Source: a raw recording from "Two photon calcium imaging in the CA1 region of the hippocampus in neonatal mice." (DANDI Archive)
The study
The authors image hippocampal CA1 with a two-photon microscope in unanaesthetised, head-fixed mouse pups 5 to 12 days old, usually recording spontaneous movements as well. They ask how the activity of pyramidal cells and inhibitory interneurons relates to the pup's own movements, and whether that changes with age.

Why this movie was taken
It is one of many recordings of spontaneous activity, not chosen for what it shows and possibly uneventful. Wild-type (Swiss) pup, postnatal day 10, CA1 pyramidal cell layer; no stimulus. GCaMP6s (AAV1, Syn promoter, injected into the ventricle at birth) is expressed in pyramidal cells and interneurons, with no marker to separate them; brightening reports calcium rises. One grey panel, 1 µm per displayed pixel (nominal; enlarged 2x), about 354 x 350 µm. 170 frames, 0 to 59.46 s, about 0.35 s apart, each the average of 3 raw frames (759-1268 of 12500), so faster changes are blurred. Mean running speed per 3 s (unit not given): 0.1, 0.1, 0.2, 0.1 over 0-12 s, then 0.0 to the end. Motion-corrected by the authors, edges trimmed, lightly smoothed, fixed contrast; bleaching not corrected. Body movements can still shift the focal plane.

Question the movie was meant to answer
Which cells change in brightness, when, alone or together, and does this bear any relation in time to the pup's movement?

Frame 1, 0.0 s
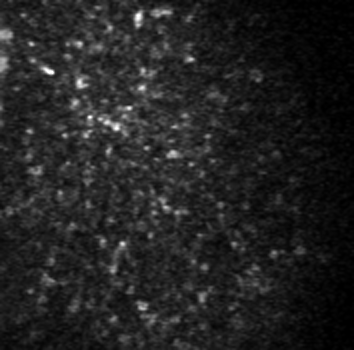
CA1 pyramidal neurons sit here in a densely packed layer, crossed by dendrites and axons and regulated by sparser GABAergic interneurons. When a neuron fires, calcium enters through voltage-gated channels and binds GCaMP6s. The sensor brightens within a few hundred milliseconds and fades over a second or more, so bursts register better than single spikes. In other work on newborn rodents, twitches and limb movements send sensory feedback that recruits CA1 cells together. Around the end of the first postnatal week and into the second, growing perisomatic inhibition loosens that link, and movement can instead be followed by reduced firing. At day 10, this pup probably lies near or just past that switch. The recording asks whether cells fire alone or together, and whether this follows the slight movement during the first 12 s or the stillness afterwards.

At this moment the layer shows no population-wide calcium rise: most cells are barely above background, among scattered bright spots. One soma forms a partial ring around a dark centre, as expected when GCaMP stays out of the nucleus. Short streaks and a beaded row are probably neurites. One frame cannot separate active cells from strong expressers, and the dark flank may reflect poor focus or expression rather than silence.

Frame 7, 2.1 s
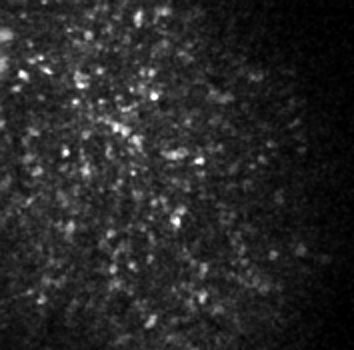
CA1 brightens over these two seconds more than it dims. Signal averaged over the field rises by about 17%, and roughly four in ten profiles gain clearly while one in ten fades. A mere exchange of structures would balance gains and losses, so some of this is probably calcium entering cells and neuropil, although the plane is also unsteady. From about 1.1 s a paired structure in mid-layer brightens, followed by several compact spots, probably somata or cut neurites, up to 2.1 s.

Meanwhile the bright streak and short neurite lose signal. In the beaded row, beads fade at one end and new ones appear at the other, as expected if an oblique neurite is sectioned at a changing depth. A calcium wave along it is less likely.

The pup is moving slightly, and frames are unevenly smeared, so the brain is probably being jostled. Staggered firing linked to that movement and tissue displacement are both likely here, and GCaMP6s alone cannot apportion them.

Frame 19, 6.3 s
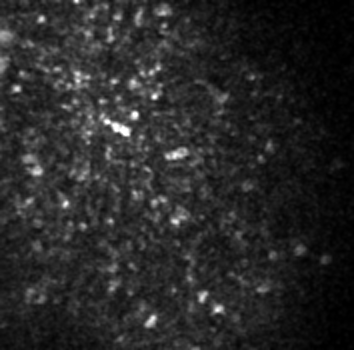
CA1 still shows no synchronous burst. Over these four seconds about as many profiles lose signal as gain it, which fits staggered activity, slow movement through the focal plane, or both. In the beaded row, the pale end segment fades by about 4 s while the central beads strengthen and another joins at the opposite end from 4.9 s. This supports an obliquely cut neurite, although real calcium entry could add to its brightness.

A compact profile beside the row emerges at about 4.2 s and stays bright to 6.3 s, as does one deeper in the field. A GCaMP6s transient normally rises faster than it decays, so these plateaus suggest either sustained firing or structures that came into focus and stayed there. From 5.6 to 6.3 s the layer is nearly stable: the bright profiles keep their places while a thin curved process becomes visible leading to a soma-like profile. That process could be a slightly different section or a neurite filling with calcium. Movement is slight throughout, and its 3 s averages are too coarse to link it to any single cell.

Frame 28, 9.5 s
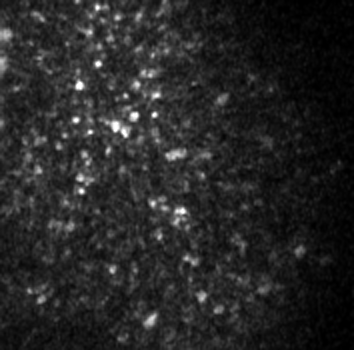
CA1 changes piecemeal again, with no shared burst. Compact profiles about 7 µm across at half height, plausibly somata or their caps, emerge one after another in the tissue around the beaded row: one by 7.0 s, several more by 8.4 s, others at 9.1 s. Most then stay bright rather than decaying, which fits somata drifting into focus or staggered, sustained firing better than a chain of brief calcium transients. The curved process fades while its soma-like end persists, and the outer bead of the row dims and separates from its neighbour; both suggest some sectioning at a changing depth.

One spot near the field's upper edge is a better candidate for firing: it appears within a third of a second at 6.7 s, holds to about 8.4 s and has lost half its signal in place by 9.5 s. A fast rise with a slower fall and no change of position is what a burst reported by GCaMP6s looks like, though a passing structure could do the same.

Running speed was highest, though still slight, at 6–9 s. New profiles keep appearing beyond that bin, so the overlap could reflect displacement, motor-related input or coincidence.

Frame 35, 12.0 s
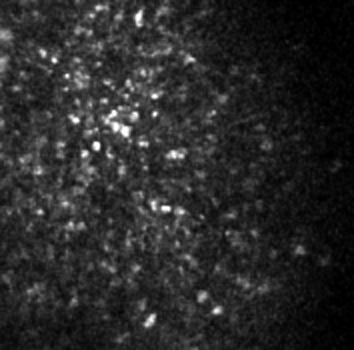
CA1 gains signal modestly across the field, by about 15% between 9.9 and 11.6 s, with some four in ten profiles rising and one in ten falling. This is too small and staggered to call a burst, but it is more than an exchange of structures. The best single candidate for firing is a compact, soma-sized profile beside the bright central group: absent at 11.3 s, visible at 11.6 s and strong by 12.0 s, while that group barely changes. A GCaMP6s rise could be this fast, but only its decay would distinguish it from a cell entering focus.

Elsewhere the section probably shifts as well. Two compact profiles in the upper field give way to fainter or broken-up signal, a patch below the central group spreads and then fades, and in the lower row one bead dims as its neighbour brightens by 11.3 s. An elongated profile near the upper edge brightens by about 9.9 s and remains bright, so it shows no transient-like decay.

Movement is minimal in this bin (0.1) and zero afterwards. If body movement drives these changes, by displacement or by sensory feedback, they should now slow; if they continue, slow tissue drift or ongoing activity becomes likelier.

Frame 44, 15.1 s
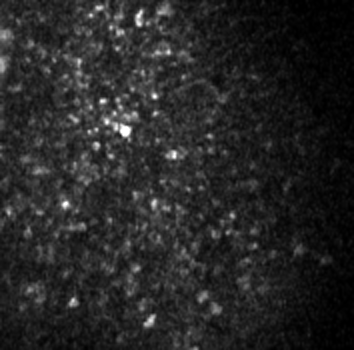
CA1 gives its most transient-like signal so far while the layer as a whole quietens: field-wide signal falls by about a tenth, and profiles losing signal outnumber those gaining it by nearly three to one. The soma-sized profile beside the central group, which appeared at 11.6 s, stays bright through about 13.4 s and then dims steadily in place to 15.1 s. A fast rise and slower fall suit a GCaMP6s transient, probably from one cell's burst. The group's brightest member also stays bright, but it sits at the ceiling of the display, so its steadiness says little about focus.

The decay is not decisive, because the beaded row fades over the same seconds, its outer bead first. The thin curved process also returns, faintly from 13.0 s and clearly by 15.1 s, either because the tissue has moved back toward its depth at 6.3 s or because calcium has filled it again. Another compact profile, in the tissue beside the row, brightens sharply by 13.4 s but then stays bright, which leaves sustained firing or a focus change open.

The frame-to-frame smearing seen earlier stops as running reaches zero, so brain movement probably eases too. Activity persists, which means running is not required for it, although twitches or breathing could still shift the plane.

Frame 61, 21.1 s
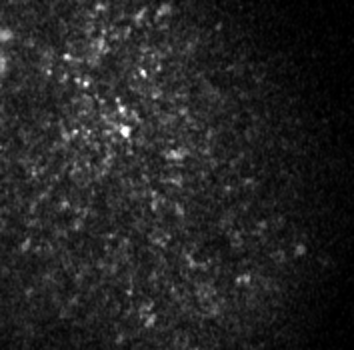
CA1 shows no shared burst and grows quieter: many more profiles fade than brighten over these six seconds, and by 21.1 s fewer than half as many compact profiles stand out as at 12–13 s. Within that decline, one small coincidence stands out. Two compact profiles flanking the central group both dim at 16.2 s, brighten by 17.2 s, then fade unevenly until little remains at 21.1 s. One is the cell that brightened at 11.6 s, now giving a second rise and slower fall in the same place, with the same shape. That suits repeated firing in a few cells, perhaps sharing input. Their joint dip could still be a brief focal shift; the group's brightest member cannot rule it out, because it is too bright for the display to register a small change.

The section may also vary: the thin curved process is lost by 17.2 s, a short neurite-like segment joins the group at 18.3 s and later breaks into beads, and several lower-field profiles fade or turn diffuse.

Running has been zero since 12 s. The slow loss of active profiles fits activity subsiding after movement, although slow drift could also contribute.

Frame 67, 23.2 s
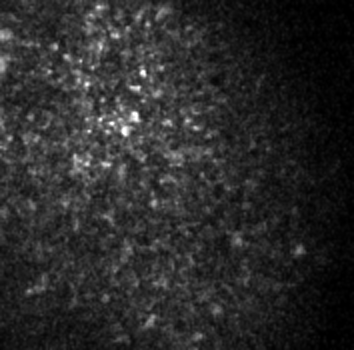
CA1 begins its first field-wide rise. From 22.2 s signal climbs in somata and in the tissue between them, and by 23.2 s it is up by nearly a quarter averaged over the field. Some 44% of profiles gain clearly while 11% fade. A soma-sized profile beside the group's brightest member doubles between 22.2 and 23.2 s, small profiles appear below the group at 22.9 s, and more emerge around it by 23.2 s. The most likely cause is a population calcium rise, with many pyramidal cells and the neuropil around them driven by shared input. In other work, CA1 of this age shows intermittent network bursts separated by quiet [PMC11489827], and diffuse neuropil signal can track collective firing, as shown in striatum [PMC6338468].

A change of focal plane is less likely as the main cause, because it should lose about as many structures as it gains. It may add a little: the neurite-like segment joining the group fades from 21.8 s, a paired profile in the lower field is lost by 23.2 s, and a faint ring, probably a soma cut through its nucleus, appears beside the group. The bodies at the far edge of the field keep their brightness.

Running speed is zero, so running is not required. A shared decay in place would further favour firing.

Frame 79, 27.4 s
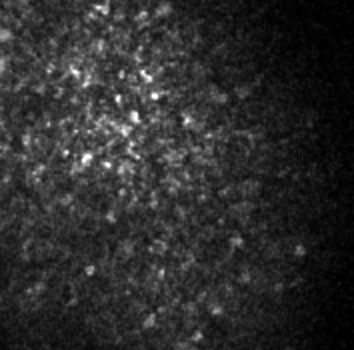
CA1 completes the field-wide rise that began at 22.2 s and then partly relaxes, the clearest population event so far. Signal peaks at 23.9 s, about 40% above its level at 22.2 s; some 63% of profiles have risen and only 3% have fallen, while bodies at the field's edge barely change. At the peak, two compact profiles above the central group, a short row beside it and a patch farther off all brighten on top of a general lift in the tissue between them. They stay bright at 24.6 s, dim by 25.3 s and are mostly faint by 26.0–26.7 s, as the field loses about an eighth of its signal. Gains so widespread, with almost no losses, followed by fading in place, suit GCaMP6s reporting many cells and neurites driven by shared input. A brief change in depth is less likely, though the patch below the group does condense into a compact spot by 24.6 s.

A second, smaller rise follows. Between 26.0 and 27.4 s about a quarter of profiles gain again, thin oblique processes and new compact spots appear near the group, and a ring, probably a soma cut through its nucleus, becomes clear in the lower field. Either a weaker bout of activity or a slightly different section would explain this. Running is zero throughout and the frames show no sudden smearing, so no movement is evident at the onset, though a small twitch could be missed.

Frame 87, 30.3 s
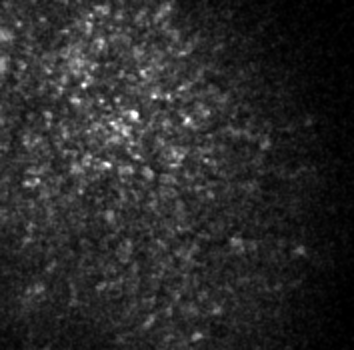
CA1 shows no new shared burst. Its overall signal stays raised and ebbs slowly, by about 7%, while the bright profiles drop out at different times. Lingering neuropil calcium or continued low-level firing could sustain that level; individual cells evidently follow their own course. A soma-sized profile below and to one side of the central group, bright at 27.4–27.8 s, dims by 28.5 s and is faint by 29.9 s. That smooth decline over about two seconds suits GCaMP6s decay after firing in one cell.

Its timing is ambiguous, however, because the ring-like soma and a compact profile in the lower field are also lost by about 28.5 s. Faint oblique processes then come into view there, clearest at 29.2 s. By 29.9 s a steady spot above the group has weakened and gained a small neighbour, more like a changed section through a neurite than a calcium rise. A broader, soma-like profile emerges by 28.9 s and persists without decaying.

The upper of the central group's two main profiles, now its brightest, persists along with several lower profiles, so the plane probably shifts only slightly or unevenly. Running remains zero.

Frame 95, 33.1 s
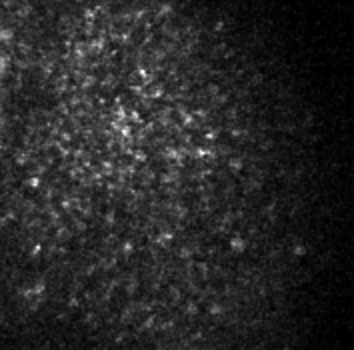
CA1 signal ebbs across the field rather than bursting: it falls by about 9%, and profiles that dim outnumber those that brighten two to one. Calcium declining after the earlier field-wide rise is the simplest explanation, with small changes of section added to it. The upper of the central group's two main profiles, bright since 23.2 s, holds until about 32.0 s and then dims in place, losing about a third of its signal by 33.1 s, while its lower neighbour is unchanged and becomes the brighter of the two. A fall in one cell beside a steady one suits calcium declining as that cell stops firing, although the group's outline is also rearranged slightly.

Two spots above the group, too small to be whole somata and probably cut neurites, are strongest together at 32.0 s and nearly gone by 33.1 s. Brief shared calcium entry is possible. As they fade, thin curved outlines appear nearby at 32.7 s, probably neurites or the rims of somata, a spot below the group is lost, and new profiles emerge toward the dark flank and in the lower field.

Running remains zero, so it does not accompany these changes. The new lower-field profiles would be better firing candidates if they decay in place.

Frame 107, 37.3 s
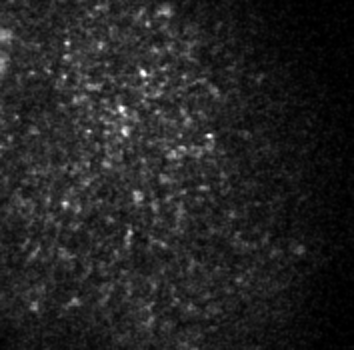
CA1 again shows no shared burst, but one cell is a reasonable candidate for recent firing. An isolated soma-sized profile far from the central group, on the side away from the dark flank, stays bright at 33.1–33.8 s, dims by 34.5 s and is gone by 35.2 s, without obvious movement. That suits GCaMP6s decay, although loss of focus is possible.

The lower-field profiles fare worse in the decay test: the brightest spreads and breaks up from 33.8 s, while its neighbour toward the dark flank largely persists. Small spots appear below the central group at 33.8–34.5 s and are mostly lost or rearranged by 35.2 s, and a short neurite-like streak follows. A nearby profile emerges as a point at 35.9 s, lengthens by 36.6 s and broadens by 37.3 s, as expected when focus moves from a cell's edge into its body.

The central group's lower member remains visible throughout while its neighbours are replaced, so the shift is probably small. Running remains zero.

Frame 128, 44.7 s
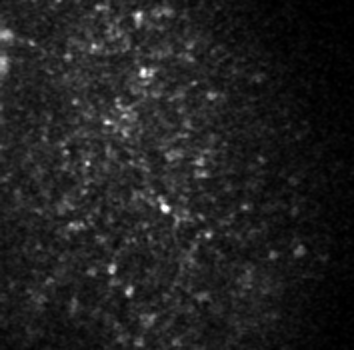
CA1 has no convincing shared burst here; its signal sinks to the lowest level so far. Single profiles still behave like firing cells. One in the lower field is absent at 40.5 s, appears at 40.8 s, peaks by 41.2 s and fades over the next three seconds, the fast rise and slow fall of a GCaMP6s transient. Another, toward the dark flank, is absent at 40.8 s, bright by 42.2 s, still bright at 43.6 s, and dims at 44.7 s as its close neighbour brightens. The thin curved process also returns at 43.6 s.

A different kind of change follows between 43.6 and 44.7 s. The whole image softens and rearranges within a few frames, more abruptly than at any earlier time, while overall signal hardly alters. The central group's lower member weakens as the group breaks up, the curved process is largely lost, and two compact profiles appear in the lower field. Loss of sharpness together with gains and losses suits a brief shift of the brain, probably from a movement such as a twitch that the running record does not register. A mid-field profile, only a faint point at 43.6 s, becomes bright beside thin oblique processes by 44.3 s; that cell could have fired or been brought into focus.

Running remains zero.

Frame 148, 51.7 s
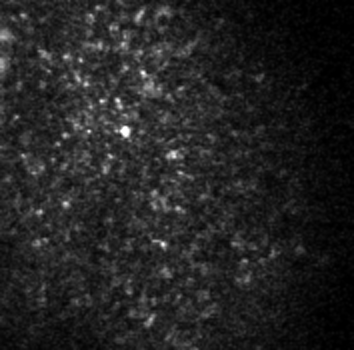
CA1 again shows no shared burst; it steadies after the disturbance at 44 s, and more compact profiles stand out through about 48 s. In the central group, the soma-sized lower member rises from a faint patch at 44.7 s to a clear spot by 45.7 s, is strong by 48.2 s and still bright at 51.7 s. It had been bright just before the disturbance, so much of this first recovery is probably the cell coming back into focus. Its later gain and long plateau suit repeated firing or a better-centred section, not a single brief burst.

The mid-field profile that appeared at 44.3–44.7 s stays compact to about 46.4 s and then dims over three to four seconds in place. Two neighbours in the same row brighten at 46.8–47.1 s, and by 49.6–51.0 s the site is a diffuse, partly ring-like patch. The same row of profiles was bright at 11.6 s, so these are probably the same cells or processes active again. Dimming suits calcium decay; the ring-like end suggests that the section also changed. A short neurite-like streak emerges below it by 49.3 s and persists.

Running stays at zero. A brief movement followed by extra activity would fit sensory feedback, but refocusing alone could look alike.

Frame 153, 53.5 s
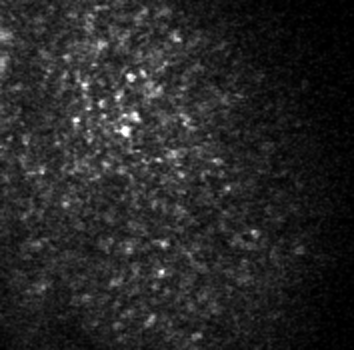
CA1 begins another rise across the field, slower than that at 22–24 s: signal gains about 14% in under two seconds, with twice as many profiles rising as falling. A gradual build-up in neuropil and somata is likely, with cells joining one after another. Beside the strong soma-sized profile, at the site of the group's former upper member, a small point at 52.1 s enlarges until about 53.1 s and more than doubles in signal by 53.5 s, while the strong one barely changes. A cell that fades and then returns in the same place is more easily explained by renewed firing than by passing tissue, although its growth in size could also mean that it is moving into focus.

Two compact profiles are also good candidates for firing. One above the group goes from a faint disc at 53.1 s to bright at 53.5 s in the same place, and another toward the side away from the dark flank sharpens in the same step. GCaMP6s can rise this fast; a decay in place would strengthen the case.

Sectioning may still change too: the ring-like soma near the upper edge loses its outline by 52.8 s, a diffuse lower-field patch condenses into a spot, and the mid-field patch keeps fading. Running stays at zero, so it accompanies none of this.

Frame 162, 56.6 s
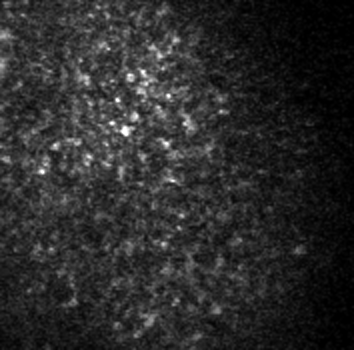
CA1 signal levels off, dips slightly around 55.6 s and then starts to climb again from 56.3 s. One firing candidate passes the test of decaying in place: the compact profile on the side away from the dark flank stays bright at 54.2 s, shrinks and dims through 54.9 s and is gone by 55.6 s. That suits GCaMP6s decay after one cell's burst, while the strong soma-sized profile in the central group holds throughout.

The candidate above the group fades by 54.9–55.6 s as a small neighbour comes and goes, then partly returns by 56.3–56.6 s with a ring-like outline. The strong soma's companion also loses nearly half its signal by 55.9 s and recovers by 56.6 s. Both recoveries coincide with the new climb across the field, so renewed firing on shared input is a good explanation. A brief depth excursion could contribute: a beaded neurite shows between 54.5 and 55.6 s and is largely lost by 56.6 s, and a thin curved process appears at 55.6 s. Running stays at zero.

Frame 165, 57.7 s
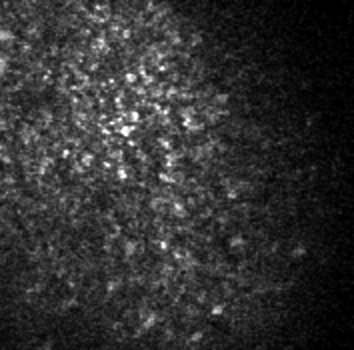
CA1 undergoes its second rapid field-wide rise. Signal climbs by a further fifth in about one second, in somata and in the tissue between them, and about four in ten profiles gain clearly while one in twenty fades. As at 22–24 s, gains on this scale with so few losses suit a population calcium rise driven by shared input better than one section of tissue replacing another.

The strong soma's companion brightens in place between 56.6 and 57.3 s and stays bright, as it also did during the rise at 22–24 s, so the same cell probably takes part in both. One compact lower-field cell strengthens steadily without obvious reshaping. Small spots, probably neurites or the edges of somata, appear beside the strong soma by 57.0 s and strengthen by 57.7 s, and below it a faint streak becomes a compact profile by 57.3 s and a bright pair of spots by 57.7 s.

Some change of section probably accompanies this: a short neurite-like segment breaks up as a separate spot emerges, the process in the lower field fades, and the ring-like candidate above the group fills in at 57.0 s. Calcium alone should not rearrange structures in this way. Running stays at zero, and no sudden smearing of the image marks a movement.

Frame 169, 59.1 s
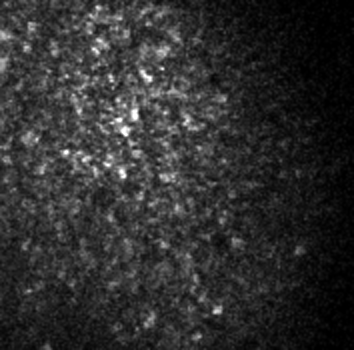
CA1's second rapid rise reaches its peak and begins to subside. Signal is highest at 58.1–58.4 s, about a third above its level at 56.3 s with more than half of all profiles raised, and it falls by about a tenth by 59.1 s, when dimming profiles outnumber brightening ones two to one. A rise of under two seconds and an early decline across the field suit a population calcium event reported by GCaMP6s.

Single structures differ. The candidate above the central group reopens into a ring by 58.1 s, then fades to almost nothing by 59.1 s; it may be a soma passing through the focal plane or one whose calcium has fallen. Beside it, a cluster of spots strengthens into an elongated profile between 58.1 and 58.4 s and persists, thin processes show nearby at 58.8 s, and spots toward the dark flank fade. The strong soma, its companion and the steady lower-field cell stay bright, so any shift in depth is probably small or uneven.

Running is still zero. Over the minute, both rapid field-wide rises and several isolated transients occurred without running, though unrecorded twitches cannot be excluded.

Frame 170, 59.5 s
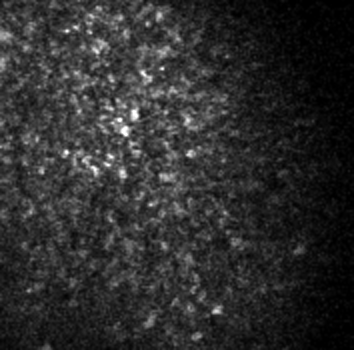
CA1 ends the recording as the field-wide rise subsides: signal falls another 4% over this last third of a second, about an eighth below its peak at 58.1 s, while most single profiles hold. The strong soma and its companion stay bright, so the companion's latest rise has not yet decayed. The best late candidate for single-cell firing is a compact profile between the central group and the dark flank, barely above background at 59.1 s and clear now. GCaMP6s can rise this fast, but the recording stops before any decay could separate firing from a cell entering focus.

Below the group, spots rearrange into short curved segments, the elongated profile above it loses signal at its lower end, and the thin processes nearby are largely lost. Such reshaping suggests a slight change in section, though steps this small approach frame-to-frame noise. Running is zero, so it accompanies none of this.

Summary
CA1 pyramidal neurons, regulated by GABAergic interneurons, admit calcium when they fire; GCaMP6s then brightens quickly and fades over a second or more. In this P10 layer two kinds of activity show. Twice, signal rose rapidly across the field, in somata and in the tissue between them: by about 40% at 22.2–23.9 s and by a third at 56.3–58.1 s, on top of a slower climb from 51 s. More than half of all profiles gained and under a tenth faded, then the signal declined, slowly and incompletely after the first event. These are most likely population calcium events, such as the intermittent network bursts known in CA1 at this age [PMC11489827]; recordings of other pups show rises of similar size. Between them, single profiles gave transient-like changes: a central-group cell (11.6–15 s, repeated at 17 s), a lower-field cell (40.8–44 s) and an isolated profile (53.5–55.6 s). The sampled section also shifted, most clearly at 44 s, when the image softened and rearranged abruptly, probably through an unrecorded movement. Bodies at the field's edge kept their brightness to about 10%, so net displacement was probably small or uneven. Sparse firing, two shared rises and some change of section fit best.

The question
Cells changed both alone and together. Single profiles brightened and faded independently for most of the minute, and many rose together at 22–24 and 56–58 s. Both rapid shared rises came at zero running speed, so running is not required for them, and no movement is evident at their onsets. Slight running (0.1–0.2) lasted only through the first 12 s. Bright compact profiles became most numerous at about 9–15 s and then roughly halved by 21–24 s, and a second recording of this pup shows the same build-up and decline around running. That suggests more cells active during and just after movement, but it is one episode per recording, and brain movement then also disturbs the image. Activity also picked up modestly after the disturbance at 44 s. Unrecorded twitches and the 3 s speed averages prevent a firmer conclusion, and one pup cannot show a change with age.

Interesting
1. Two neighbouring central-group profiles vary separately: the lower is dominant at 15.1 s, the upper at 30.3 s, and both are bright at 53.5 and 59.5 s. The upper one brightens in both rapid field-wide rises. Nearby neurons may differ in how strongly they join shared events, or the plane may revisit them. Confidence is moderate for the pattern, low for the cause. Volumetric imaging with a calcium-insensitive second fluorophore would test this.

2. The bodies at the field's edge hold their signal while the layer's changes. The profile beside the dark flank persists in place but varies about twofold, and an elongated lower-field cell about threefold. The steady bodies could be strong expressers, cells with high resting calcium, or interneurons. Confidence is high for persistence, low for identity. An interneuron marker and post hoc staining would help.

3. The diffuse signal rises with the somata in both rapid events, in all quarters of the field, and ebbs slowly over about ten seconds after the first. Neuropil calcium probably rose with collective firing, as neuropil does in striatum [PMC6338468], but a change of depth could add to it. Confidence is moderate. Neuropil traces, the second fluorophore, and simultaneous field-potential and twitch recordings would distinguish these.

